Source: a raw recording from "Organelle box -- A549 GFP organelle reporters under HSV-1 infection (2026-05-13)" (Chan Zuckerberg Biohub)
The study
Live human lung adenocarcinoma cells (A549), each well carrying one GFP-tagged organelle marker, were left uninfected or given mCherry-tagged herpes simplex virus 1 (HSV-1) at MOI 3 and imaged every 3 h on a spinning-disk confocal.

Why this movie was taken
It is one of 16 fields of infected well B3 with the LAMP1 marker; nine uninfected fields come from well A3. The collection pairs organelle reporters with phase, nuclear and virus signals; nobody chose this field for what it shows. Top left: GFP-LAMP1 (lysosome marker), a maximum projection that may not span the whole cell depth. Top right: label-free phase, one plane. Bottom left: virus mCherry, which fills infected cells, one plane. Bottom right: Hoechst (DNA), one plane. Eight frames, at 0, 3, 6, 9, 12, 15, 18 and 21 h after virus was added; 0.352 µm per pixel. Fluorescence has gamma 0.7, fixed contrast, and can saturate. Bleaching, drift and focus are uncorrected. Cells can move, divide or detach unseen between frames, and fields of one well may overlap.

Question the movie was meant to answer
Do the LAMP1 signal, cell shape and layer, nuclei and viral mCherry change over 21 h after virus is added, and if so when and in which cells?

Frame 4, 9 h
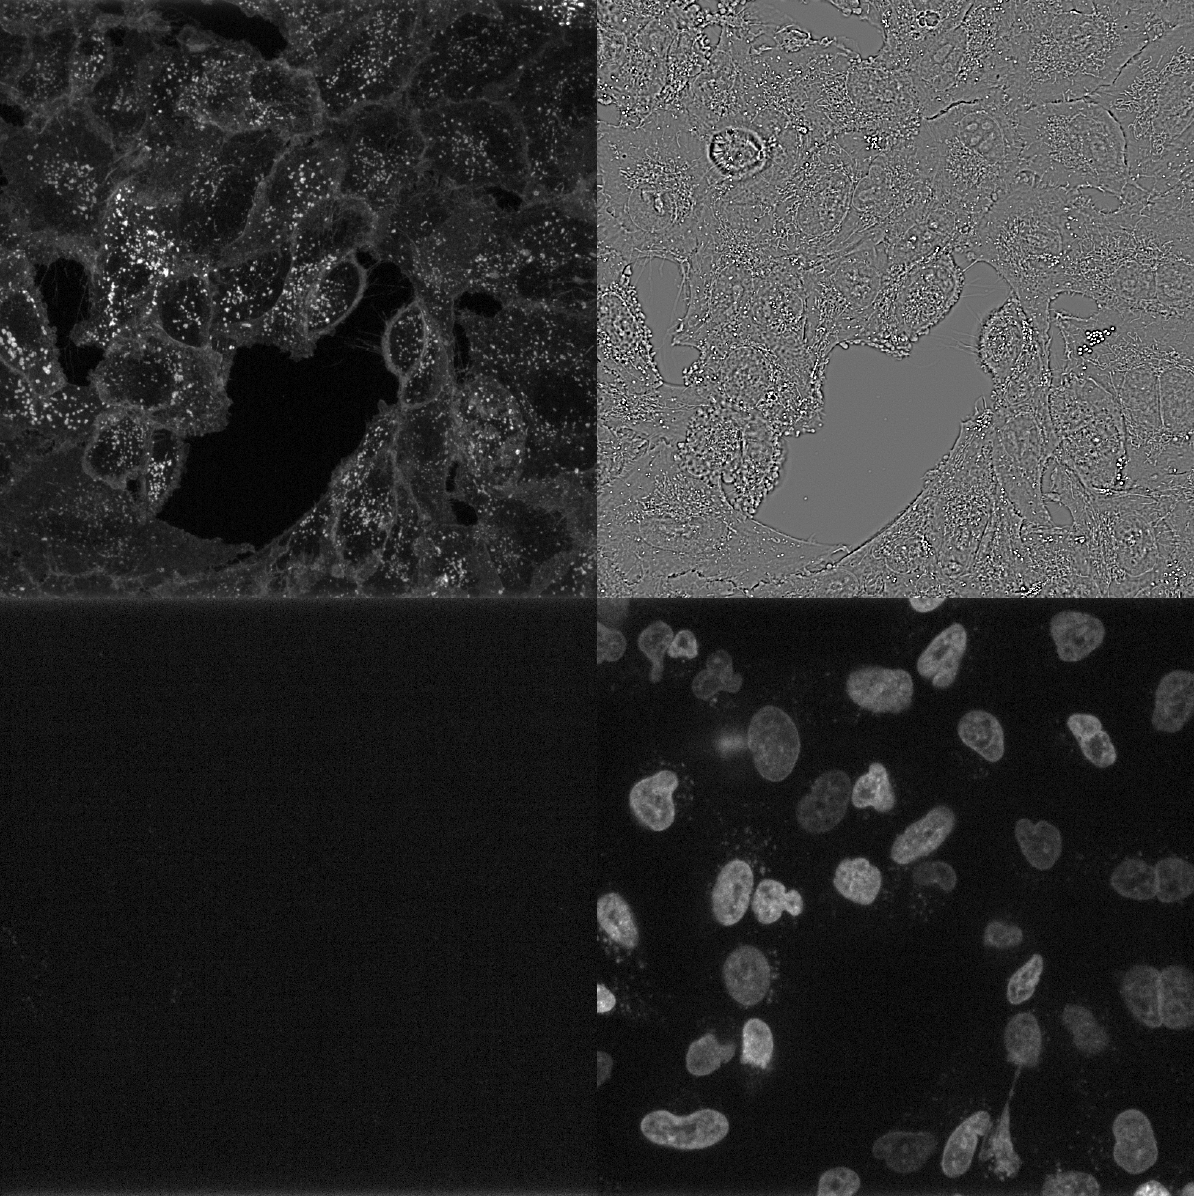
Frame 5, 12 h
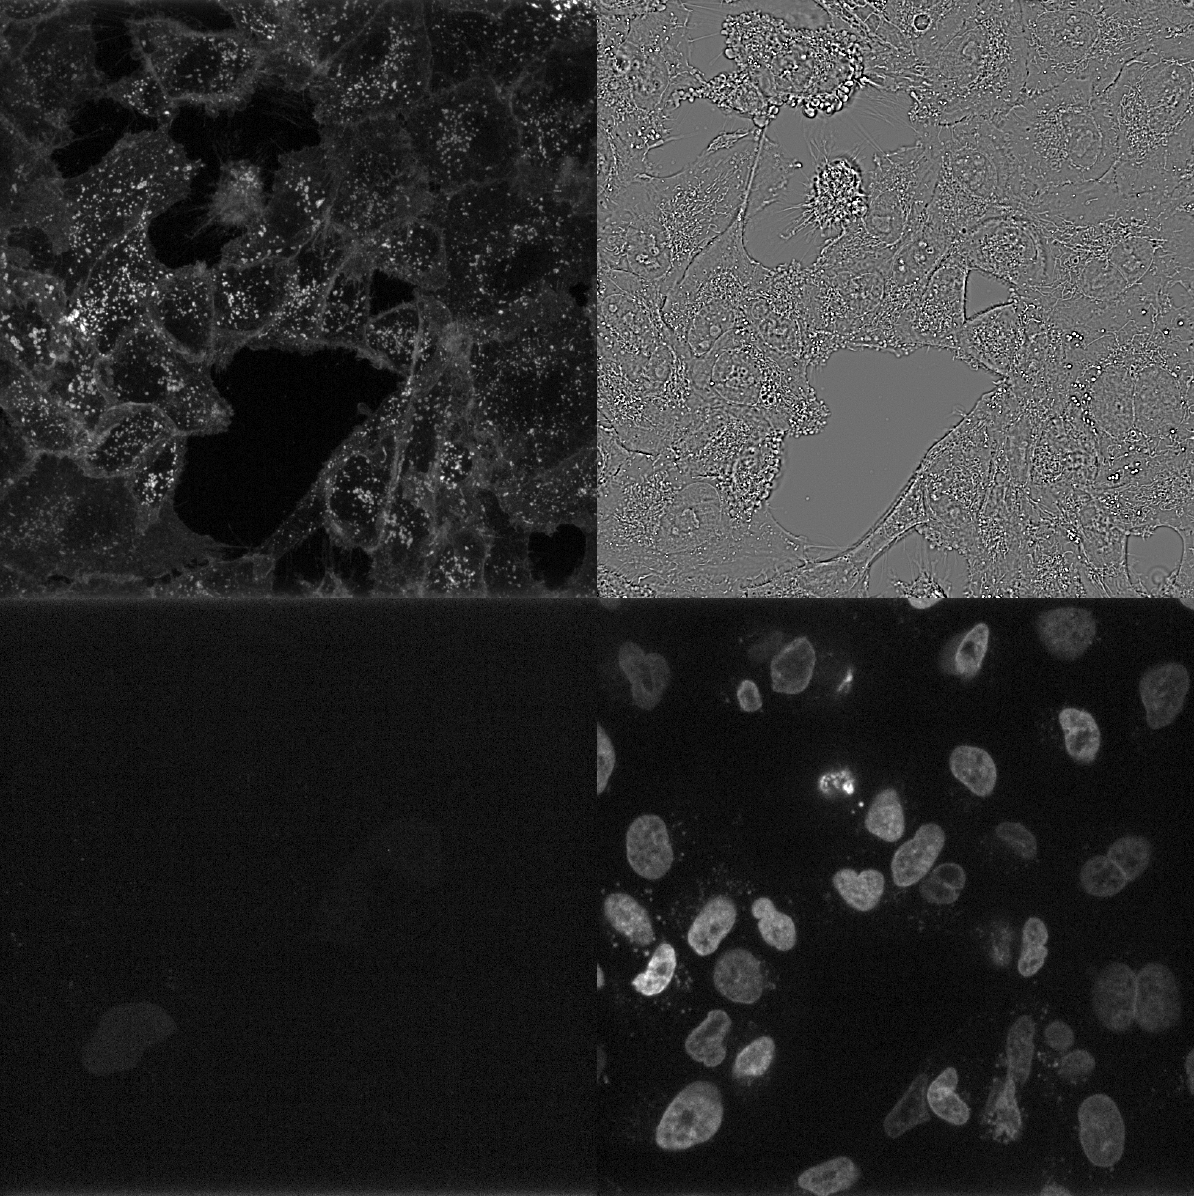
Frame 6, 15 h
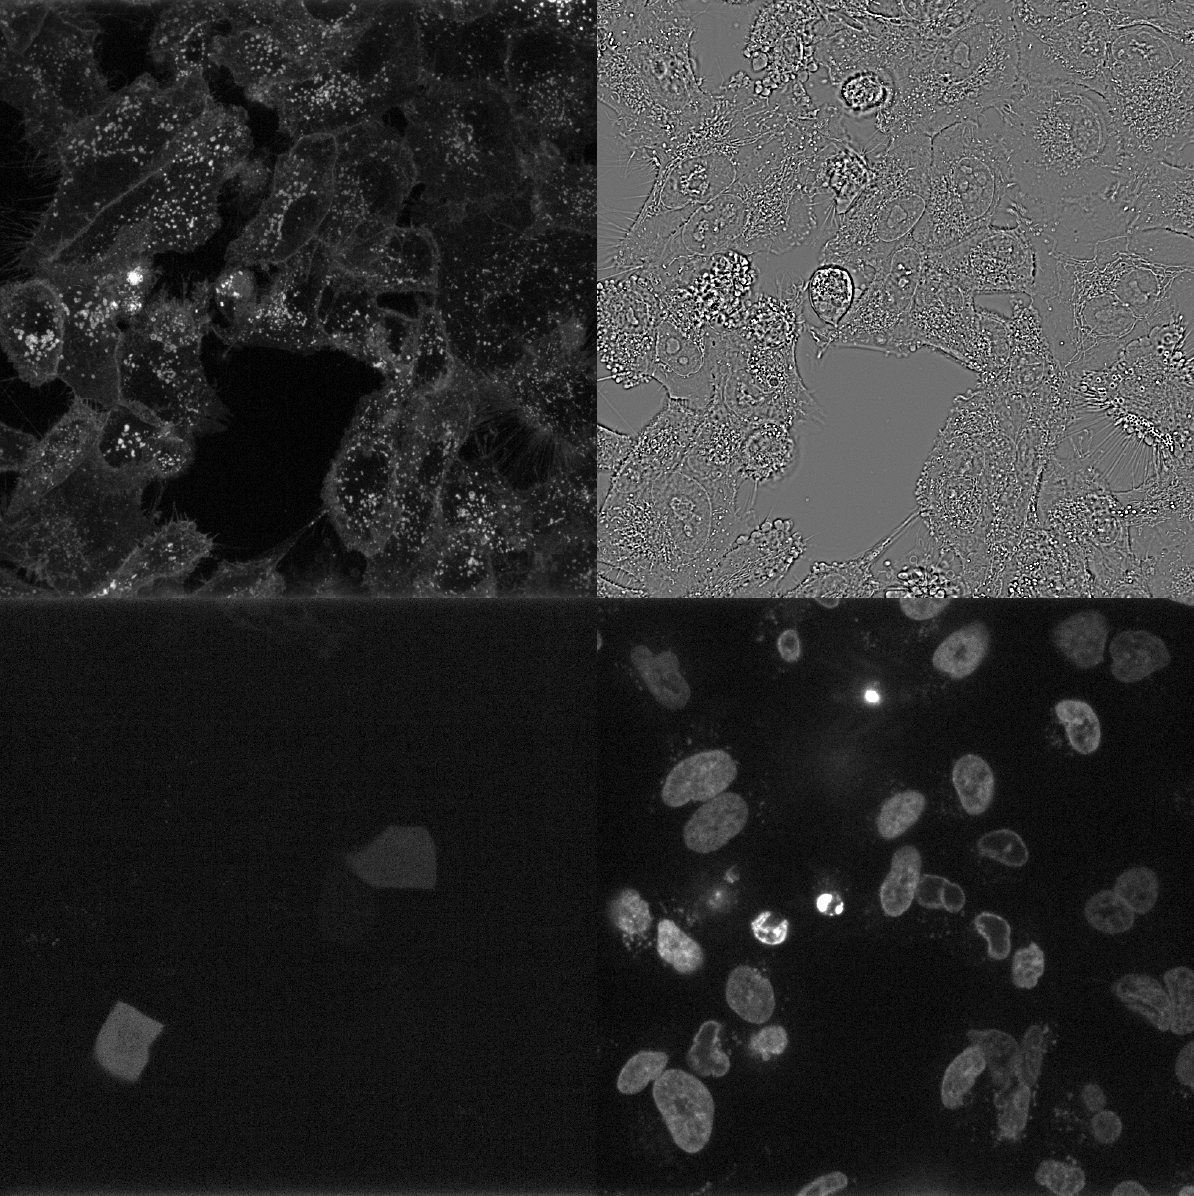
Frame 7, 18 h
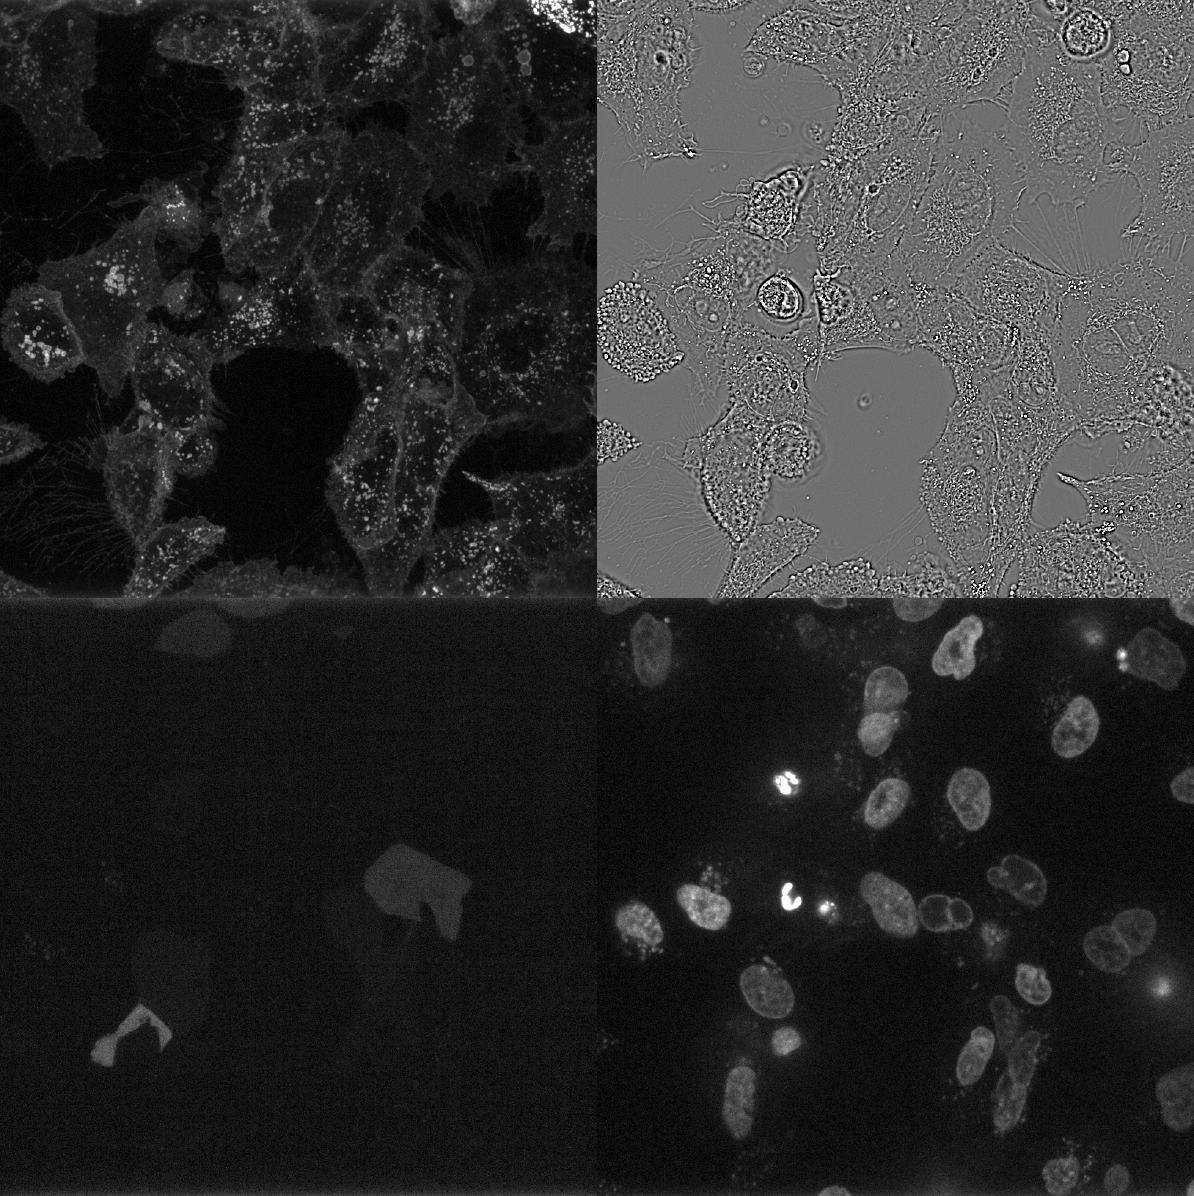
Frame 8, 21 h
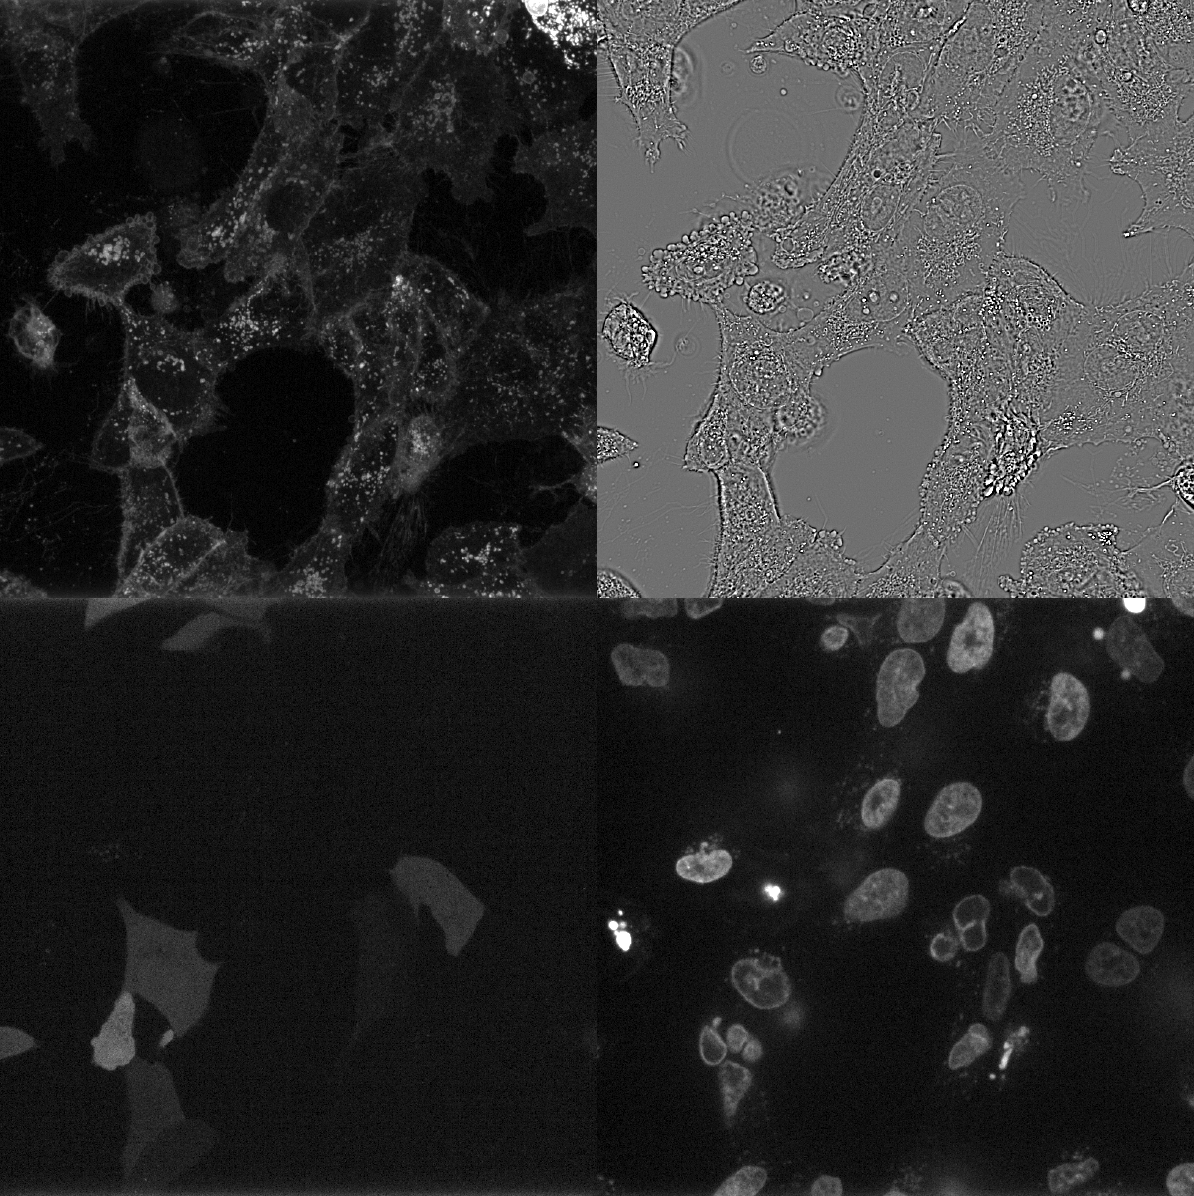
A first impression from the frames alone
Full nuclear hollowing in a cell whose viral reporter stays low for about 9 h, beside an equally hollow cell that is much brighter. Both cells start barely above background at 12 h and both have nuclei reduced to a Hoechst rim by 15 h. The right-hand cell then brightens several-fold and levels off, while the neighbour stays dim through 21 h although its nuclei are at least as hollow. If hollowing reflects replication compartments, nuclear takeover and mCherry accumulation can separate stably, not just by a delay. Inference: the dim cell may have weak late or reporter expression, host shutoff, a genome with reduced reporter expression, or a larger cell volume diluting mCherry. It could also be thin or partly outside the single mCherry plane.

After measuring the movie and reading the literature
Hollow nucleus beside a dim viral reporter
In one pair of touching herpes-infected cells the viral glow appears at the same time and both nuclei hollow out, yet one cell stays four to seven times dimmer for the next nine hours, although across the well brighter cells still tend to have hollower nuclei.

Two tests the claim needs cannot be run: mCherry was recorded in one slice, so it cannot be integrated through the cell, and no replication protein or viral DNA was labelled. What follows is about reporter brightness and a Hoechst ring, not proven viral replication.

Growing herpes compartments push host chromatin to the nuclear edge, an established effect seen with Hoechst. In one pair of touching cells right of the gap, both become faintly mCherry-positive by 12 h at equal level, 6 to 7 units. By 15 h one is at 62 and then levels near 70; the other creeps to 13-17 by 21 h. Both nuclei are rings at 15 h, and the dim, two-lobed one stays at least as hollow. The first reader's observation therefore holds for this pair, with two corrections: the dim cell is still rising, and the gap narrows from 6- to 7-fold to 4- to 5.5-fold. By area the bright nucleus is only mildly hollow after 15 h.

A technical origin is unlikely but not closed. Both channels are single slices, so no projection made the pattern; the gap is inside focused nuclei; the area-integrated gap is 3.7 to 8.6; and a nucleus touching the bright cell has no signal of its own. A depth mismatch between slices is not excluded.

Does it repeat? Hollow positive nuclei occur in all 4 infected fields (27 of 51 nucleus-frames) and in 0 of 232 control nuclei. A persistently dim hollow cell is rarer: this pair, plus a weaker case in B3_4 rising from 16 to 36. Evidence against a real separation: brighter tracks are hollower (rho -0.51 over 27 tracks, inflated by track length; -0.30 over frames), the strictest cut-off leaves no dim hollow nucleus in the automatic set, and a dim hollow nucleus in B3_2 brightened later. 'Stable separation' is thus shown for one pair over nine hours; a slow delay remains possible.

The economical reading is a ring that saturates plus ordinary variation in reporter output. Such variation is published, including compartment-size variation beside mCherry kinetics in the nearest paper I opened, and large spreads in viral transcripts and proteins. I found no single-cell comparison of ring shape with reporter level, in a limited search. One reporter-negative clean ring at 15 h is the most interesting item but is a single nucleus at a single secure time. Staining ICP8 and a late protein in dim-ring and bright-ring cells would decide. I score this as real, narrow and largely expected: mCherry brightness alone should not be used to time infection in a given cell.

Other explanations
1. Delay: the dim cell is on a slower course. For: it is still rising, the gap narrows, B3_2's dim hollow nucleus did brighten later, and brighter tracks are hollower. Against: same onset frame, ring already present at 12 h, only about 2- to 3-fold rise in 9 h. About 0.18; the movie ends too early to exclude it.
2. Thin cell or out of the mCherry plane. Against: nuclei sharp in Hoechst and the gap is measured inside them. Hoechst and mCherry slices are assumed to match in depth. About 0.07.
3. Dilution in a larger cell. Against: in-plane areas within about 1.6-fold, integrated gap 3.7 to 8.6; depth unmeasured. About 0.05.
4. Bleed-through or transfer from the bright cell. Against: own outline, same onset, touching third nucleus 0.9. Below 0.03.
5. Hollowing unrelated to virus. Against: 0 of 232 controls below 0.8. For: 4 of 244 early infected-field nuclei are mildly below it. Below 0.05.
6. Host shutoff, reporter-poor genome, fewer genomes, or a block after DNA replication: mechanisms inside the main explanation, not separable here.

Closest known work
Nearest: PMC5671993 (passages read): mCherry-NLS HSV-1 with Hoechst, per-cell time-lapse at MOI 5 in Vero; onset spread over 3 h, individual red profiles, variable replication compartment size. Same: live reporter variation with nuclear dye. Differs: A549, cell-filling mCherry; in the passages read, ring shape is not compared with reporter level. What is left as new is one neighbouring pair with that comparison.
PMC6570482 (passages read): viral transcripts 1% to over 30% among highly infected cells; load correlates with late genes. Same: expression spread. Differs: no dim cell with a fully hollow nucleus in the passages read.
PMC12153267 (passages read): late-protein sorting at 24 h; DNA replication had slowed just below the yield threshold. Same: dim subpopulations. Differs: no nuclear shape.
PMC6832731 (passages read) and PMC5378911 (abstract only): compartments push chromatin to the rim. Differs: no per-cell reporter level comparison.
PMC10374626 (passages read) and PMC7948757 (passages read): per-cell variation and staging. PMC5138200 (opened): limited genomes initiating expression. PMC10901367 (opened): timing variation in neurons.

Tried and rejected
- Polar centre/rim as a population measure: 37 of 242 controls below 0.55.
- Fixed-threshold segmentation of tracked cells: merges nuclei, misses the dim one at 15 and 18 h.
- 'Reporter-negative hollow nuclei' as a class: 14 of 198 late negatives below 0.8, but of the eight displayed only one is a clean empty ring; others are small, condensed or mild.
- Earlier claim that the mismatch is general across the well: narrowed, because strict cut-offs and track-level correlation go against it.
- Earlier count of 2 of 3 other fields with hollow positive nuclei: corrected to 3 of 3.
- Saturation and bleed-through: not the cause. Dilution: unlikely as sole cause.
- Tracks in a check are automatic links at 3 h steps; at least one (main, (111,451) to (169,391)) probably joins different cells.

